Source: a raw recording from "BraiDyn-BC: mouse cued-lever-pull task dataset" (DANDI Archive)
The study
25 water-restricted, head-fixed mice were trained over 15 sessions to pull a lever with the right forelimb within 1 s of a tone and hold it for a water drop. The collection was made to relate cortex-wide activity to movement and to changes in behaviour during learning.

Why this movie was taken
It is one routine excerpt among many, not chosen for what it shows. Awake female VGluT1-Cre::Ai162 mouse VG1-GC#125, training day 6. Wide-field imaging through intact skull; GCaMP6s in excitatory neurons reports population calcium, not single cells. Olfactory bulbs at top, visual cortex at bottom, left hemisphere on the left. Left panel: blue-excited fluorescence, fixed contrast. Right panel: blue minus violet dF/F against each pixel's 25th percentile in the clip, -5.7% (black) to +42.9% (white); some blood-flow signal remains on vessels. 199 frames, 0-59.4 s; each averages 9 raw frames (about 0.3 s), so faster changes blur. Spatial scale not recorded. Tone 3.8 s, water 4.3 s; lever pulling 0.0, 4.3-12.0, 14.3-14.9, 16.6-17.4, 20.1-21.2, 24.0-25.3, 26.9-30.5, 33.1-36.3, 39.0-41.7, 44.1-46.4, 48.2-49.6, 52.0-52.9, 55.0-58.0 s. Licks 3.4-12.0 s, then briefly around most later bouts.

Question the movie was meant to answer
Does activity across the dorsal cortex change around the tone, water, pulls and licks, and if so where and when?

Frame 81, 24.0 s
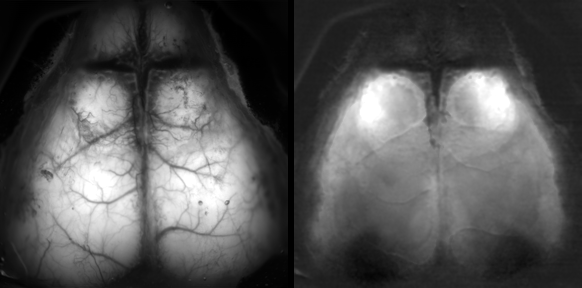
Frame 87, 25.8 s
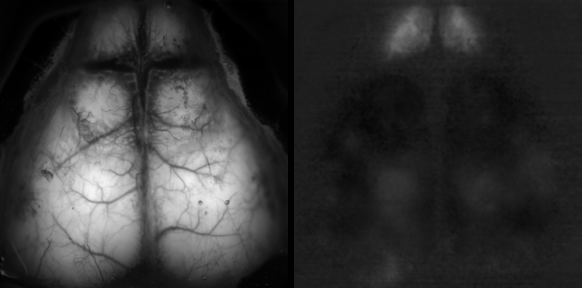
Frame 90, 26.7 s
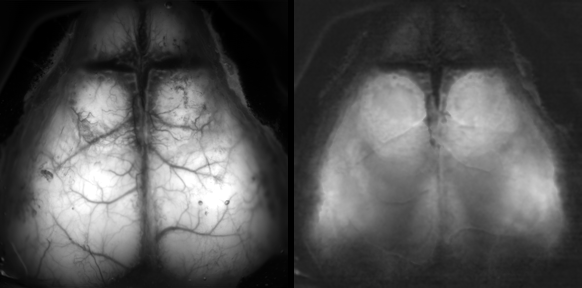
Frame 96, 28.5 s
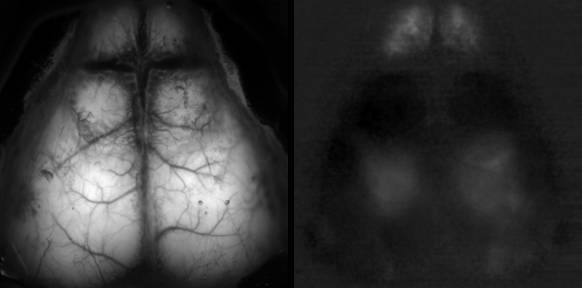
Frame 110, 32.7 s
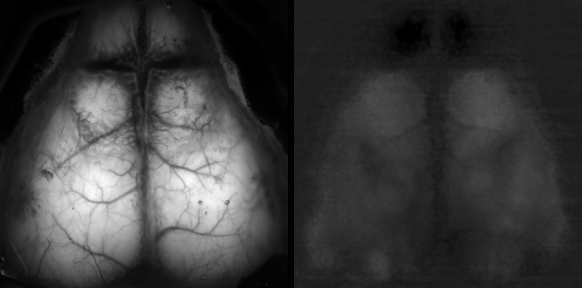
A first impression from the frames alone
Near-saturating bilateral frontolateral surges with sharp edges that rise within a frame. Seen: at 24.0, 44.1, 56.1 and 59.4 s frontal cortex on both sides goes within about one 0.3 s frame to near or at the top of the dF/F scale. At 56.1 and 59.4 s it forms a stereotyped arc with the lateral strip while parietal and visual cortex stay dark. The notes record that the 54.9 s surge halves in under 0.3 s. At 59.4 s no pull or lick is logged. Known: brief, large frontal-biased synchronous events occur in some other GCaMP6 mouse lines (PMC5604087). Inference: most surges align with pulls or licks, so a movement burst is the leading reading, but their size, symmetry and loose match to behaviour leave aberrant synchrony, or a mixture, open.

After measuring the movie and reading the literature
Sudden frontal brain flashes in one trained mouse
One mouse shows large, split-second, two-sided flashes of frontal cortex activity, eight in a minute on training day 6 mostly just before lever pulls and twelve in a minute on day 8 mostly away from any recorded pull or lick; they resemble spike-like aberrant activity that the dataset's paper says it did not find, but no electrical recording tests that.

What matters most cannot be tested here: there is no electrical recording, face video or full-rate trace, so 'epileptiform' is an inference.

What is seen is clear. In the last 36 s of the clip the frontal cortex of both hemispheres jumps eight times by 24-37% dF/F between 0.3 s frames; the next largest step is 10.9%. Five of five uncued pull bouts without a surge raise the same cortex by only 12-15% and more slowly. Blue-only fluorescence shows the same events, and the off-brain field, olfactory bulb and image position stay still. Frame averaging would shrink such peaks, not make them, but it makes any rise faster than about half a second look like one frame. The arc sparing parietal cortex is one of several patterns. The 60 s excerpt is one of many and says nothing of session-wide rate.

Is it movement? On day 6 it could be: six of seven testable surges start within 0.5 s of a pull (p=0.014), and their pulls tend to be longer with more load, not significantly. On day 8 the same mouse has twelve events past the same threshold, and one of twelve is within 1 s of any pull or lick; load is not higher in event bins. Day 2 has one event, mouse #117 one, and #53 and #87 none. Frequent events are therefore counted in one mouse of four.

Tall, narrow, bilateral, anterolateral events at above 0.1 Hz are how Steinmetz and colleagues describe epileptiform activity in other GCaMP6 lines (PMC5604087). Three measurements count against calling it that outright: prominence alone does not form a second cluster in either clip; day 8 does not stand out once scaled to its own step variability; and intermediate steps bridge the day-8 gap. I put aberrant discharge at about 0.5, strong normal movement bursts at 0.3, and a mixture at 0.13.

The source paper considers this class and says its animals showed no sign of it, citing an unavailable Fig. S2a,b (PMC12307678). This clip may be an exception, an unsampled session or a matter of criterion. The kind of event is known; what my searches of open literature did not find in print is a candidate case in a VGluT1-Cre::Ai162 mouse. Decisive tests: full-rate prominence-width plots for all mice and sessions, regression on the released videos, and ECoG in this line.

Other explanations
Rival 1 - normal but unusually strong movement or startle-like burst (pull, lick, face, whiskers), about 0.3. For: day-6 pull locking, the vigour trends, and the failure of prominence to split. Against: no positive relation between 2 s load and largest frontal step in 6 of 6 clips; 11 of 12 day-8 events lack a pull or lick within 1 s; 5 of 5 other uncued bouts show no sharp step. Face or whisker movement was not available to test.

Rival 2 - mixture: movement preparation triggering, or merging with, abnormal discharges, or discharges jerking the limb, about 0.13 as a separate account. Day-6 surge frames start 0-0.3 s before the pull record, which a 0.3 s frame cannot order; day-8 events do not give pulls.

Rival 3 - arousal or disengagement synchrony, about 0.05. For: day 8 has 28/281 trials rewarded. Against: seen on engaged day 6 too.

Rival 4 - artefact, about 0.02. Light, motion, repeated frames, subtraction and display scaling contradicted. 9-frame averaging lowers narrow peaks (simulation keeps 69-87%), so it cannot create the height. It does exaggerate sharpness: any rise of 0.3 s or less can fill 81-90% of one step, so 'one-frame rise' means only faster than about 0.5 s.

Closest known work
PMC5604087 (Steinmetz 2017), opened, nearest. Same: large, brief, bilateral anterolateral events at >0.1 Hz, visual cortex mostly spared, no obvious behavioural sign. Differs: Ai93/Ai94 with separate tTA drivers, LFP in some; Slc17a7-Cre;Camk2a-tTA;Ai93 1/5 mice, Slc17a7-Cre;Ai95 0/7; Ai162 not in the tables read. Left as new: one candidate VGluT1-Cre::Ai162 mouse, and day-6 coincidence with pulls.
PMC12307678 (source), opened: same animals, states none.
PMC9671502 (self-initiated pulls, wide-field), opened for passages: motor/limb activity develops over seconds before pulls; no tall-narrow class in the passages read.
PMC5550430 (drug-induced interictal events, wide-field), not opened beyond its search entry.
PMC13738511, opened, about 2,000 characters only, no match.

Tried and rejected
Light flash, motion, repeated frames and blood-flow subtraction: rejected. Load as predictor of the largest frontal step: no positive relation in 6 of 6 clips; the same measure tracks mean frontal activity in #53 (rho 0.83), #117 (0.53) and #125 day 2 (0.49), so it can find an effect, though only in 2 s bins. Tone-triggering on day 8: 2 of 12 within 0.5 s, as chance. One fixed spatial pattern: rejected (minimum r 0.15). Two-component fit to prominence: not supported in either clip. Scaling to each clip's step MAD: confirms day 6, not day 8. Any-region scan: single fast posterior steps also occur in #53 (48.9 s, 19%) and #117 (57.6 s, 17%), so a one-frame step alone is not diagnostic. Not possible here: full-rate data, video, whole sessions, the other 21 mice, ECoG.

